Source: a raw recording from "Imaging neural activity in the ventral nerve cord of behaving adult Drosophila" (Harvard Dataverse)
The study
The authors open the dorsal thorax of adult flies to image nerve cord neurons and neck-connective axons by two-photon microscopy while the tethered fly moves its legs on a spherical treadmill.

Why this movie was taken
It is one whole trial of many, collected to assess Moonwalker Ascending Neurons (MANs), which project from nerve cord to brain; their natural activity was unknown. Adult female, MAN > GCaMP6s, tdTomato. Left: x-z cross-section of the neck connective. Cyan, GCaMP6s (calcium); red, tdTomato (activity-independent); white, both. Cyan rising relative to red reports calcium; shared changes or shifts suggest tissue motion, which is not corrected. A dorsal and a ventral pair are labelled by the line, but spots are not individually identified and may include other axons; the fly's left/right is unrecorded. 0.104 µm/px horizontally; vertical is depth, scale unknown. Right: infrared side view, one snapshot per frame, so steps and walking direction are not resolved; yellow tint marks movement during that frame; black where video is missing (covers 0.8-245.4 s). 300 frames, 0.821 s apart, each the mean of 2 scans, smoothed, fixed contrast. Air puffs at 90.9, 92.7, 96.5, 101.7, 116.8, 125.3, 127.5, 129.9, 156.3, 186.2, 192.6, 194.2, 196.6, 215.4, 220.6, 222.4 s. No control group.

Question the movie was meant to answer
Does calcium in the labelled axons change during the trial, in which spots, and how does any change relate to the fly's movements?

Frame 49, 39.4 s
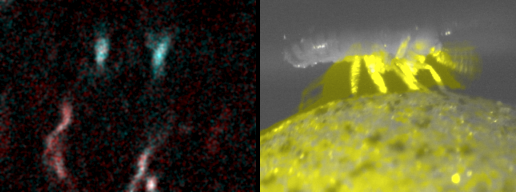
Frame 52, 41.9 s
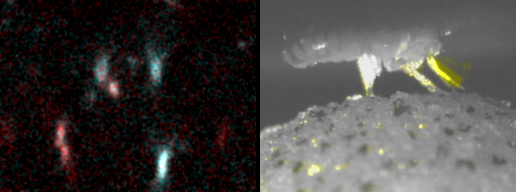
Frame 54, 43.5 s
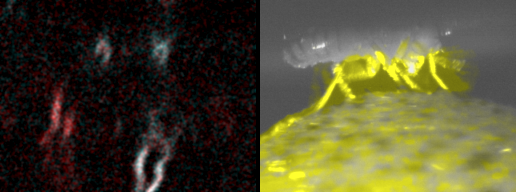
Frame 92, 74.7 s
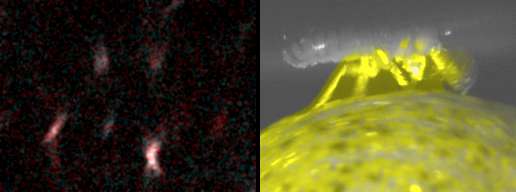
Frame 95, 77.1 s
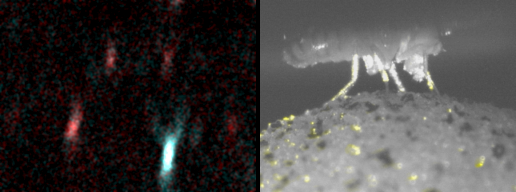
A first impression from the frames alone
The pair ignites when legs work against a slow ball and switches off during fast rotation. Across bursts at 38.6, 55, 67, 99-101, 133, 171.5 and 200.3 s, GCaMP6s rises relative to tdTomato around a drop in ball motion while legs still move, then declines during strong ball motion (for example 106.7 and 210.1 s). Fast running elsewhere (6.6, 160.9, 168.3 s) has a low ratio. This suggests that the axons report effort, pushing or a gait change rather than speed. The small rise at 239 s, during fast ball motion, is a counterexample, and walking direction is unresolved.

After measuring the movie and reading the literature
Paired axons fire at brief stepping pauses
In this movie a matched pair of nerve-cord axons brightened nine times, eight of them as the fly's legs briefly slowed on the ball, which fits the ball-pushing the original authors already reported for these neurons, although pushing itself cannot be seen here.

Force, extension of all six legs and signed ball velocity cannot be measured from one snapshot per 0.8 s, so pushing is inferred throughout.

What is seen is that the two upper axons in this neck cross-section act as one unit. Their ratios correlate at 0.956, and both rise in 9 of 9 detected bursts. The ratio rises 3.9-fold on average while the red marker changes 1.11-fold, so motion, focus or scan averaging cannot have produced it. They are presumed, not proven, to be the dorsal Moonwalker Ascending Neurons.

The first reader's onset claim holds in this movie. Leg motion is in its lowest quartile at 8 of 9 onsets and the ball is at its sharpest, hence slowest, quartile at 6 of 9; the 239 s rise has neither. The effect survives three onset thresholds and three windows. It is much weaker elsewhere: 7 of 14, 5 of 12 and 4 of 10 onsets fall in the lowest leg quartile, and the effect vanishes with a wider window. In fly3 only 5 of 20 leg dips carry an onset. Slower ball at onset is not significant in any other movie. The statistic was chosen after seeing the traces.

The claim that fast rotation switches the pair off fails. Activity is above half-maximum in 8 of 51 fastest frames against 34 of 152 others here, but in two of three other movies the pair is more often active in the fastest frames: 25 of 42 and 53 of 71. Decay in the main movie is similar with the ball still or moving, so the fading during runs is plausibly indicator decay.

Rivals: puffs are not significantly linked to onsets (3 of 6, chance 1.6, p=0.19). Stops follow onsets somewhat more often than expected in three movies, but not significantly. Posture at onset is mixed, with legs gathered, flexed or one hind leg stretched back, and clear six-leg extension is not evident.

Pushing remains the best explanation chiefly because the authors report it: dMAN events accompany anterior-posterior ball rotations made when flies extend all six legs to push down. PMC10076225 later reports pushing and backward-walking encoding for the same line, and PMC11446846 links MAN to suppressed walking in simulation. What is left as new is only the stepping pause at onset, strong in one trial of one fly and weak in three trials of two others. Interest is low.

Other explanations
1. Tissue motion, focus or processing: against, red changes 1.11-fold while the ratio changes 3.9-fold, and all 9 events involve both axons. Under 2%.
2. Air puff response: for, 3 of 6 onsets after 88 s fall within 2.5 s of a puff; against, chance gives 1.6 (p=0.19), only 3 of 16 puffs are followed, 3 onsets precede all puffs, and the other movies have no puffs. About 5%; puffs may provoke some events.
3. Halt or braking signal: for, a stepping pause at onset; against, full stops follow 0.38 of onsets v 0.23 of moving frames (p=0.27), 0.64 v 0.47 (p=0.14), 0.67 v 0.49 (p=0.17), and 0 of 10 in fly3. The direction is consistent in three movies but unproven. About 8%.
4. Backward steps or gait change without pushing: for, MANs also encode backward walking in PMC10076225; direction is untested here. About 8%.
5. Graded inverse-speed code: against, no ratio-sharpness correlation among moving frames in any of 4 movies. About 2%.

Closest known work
PMC6197219 (opened): same neurons and dataset collection; dMAN events with six-leg pushing. Differs: aligned to signed ball velocity; no leg-pause measure in the passages read. PMC10076225 (opened, passages): MAN line with a behaviour classifier that includes treadmill pushing; reports encoding of pushing and backward walking and weaker encoding of forward walking. PMC11446846 (opened, passages): in simulation MAN suppresses walking-promoting neurons; no natural MAN recording in those passages. Left as new: only the stepping pause at onset, strong in one trial and weak in three others.

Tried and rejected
Circular-shift averages showed no leg dip in the main movie and, because onsets fall in movement, higher leg and ball motion than chance in fly2; moving-frame draws were used afterwards, a choice made after seeing the traces, with no correction for multiple tests. Ball tint saturates near 1, so sharpness was used as a rough speed proxy. A leg-dip detector gave poor specificity in fly3 (5 of 20). Halting and inverse-speed readings were tested and not supported. A small fourth ROI in the other movies gave unstable ratios and was dropped.
Projection and excerpting: each frame averages 2 scans, so an axon that moves appears doubled or V-shaped and timing is no better than about 0.8 s; this blurs shape and order but cannot make green rise alone 3.9-fold. Up to 0.45% of pixels are clipped, so peaks may be underestimated. Background offsets and inverted display gamma make fold changes approximate. One side-view snapshot per frame could hide a fast push, and the still sheet given to the first reader over-represents selected moments.

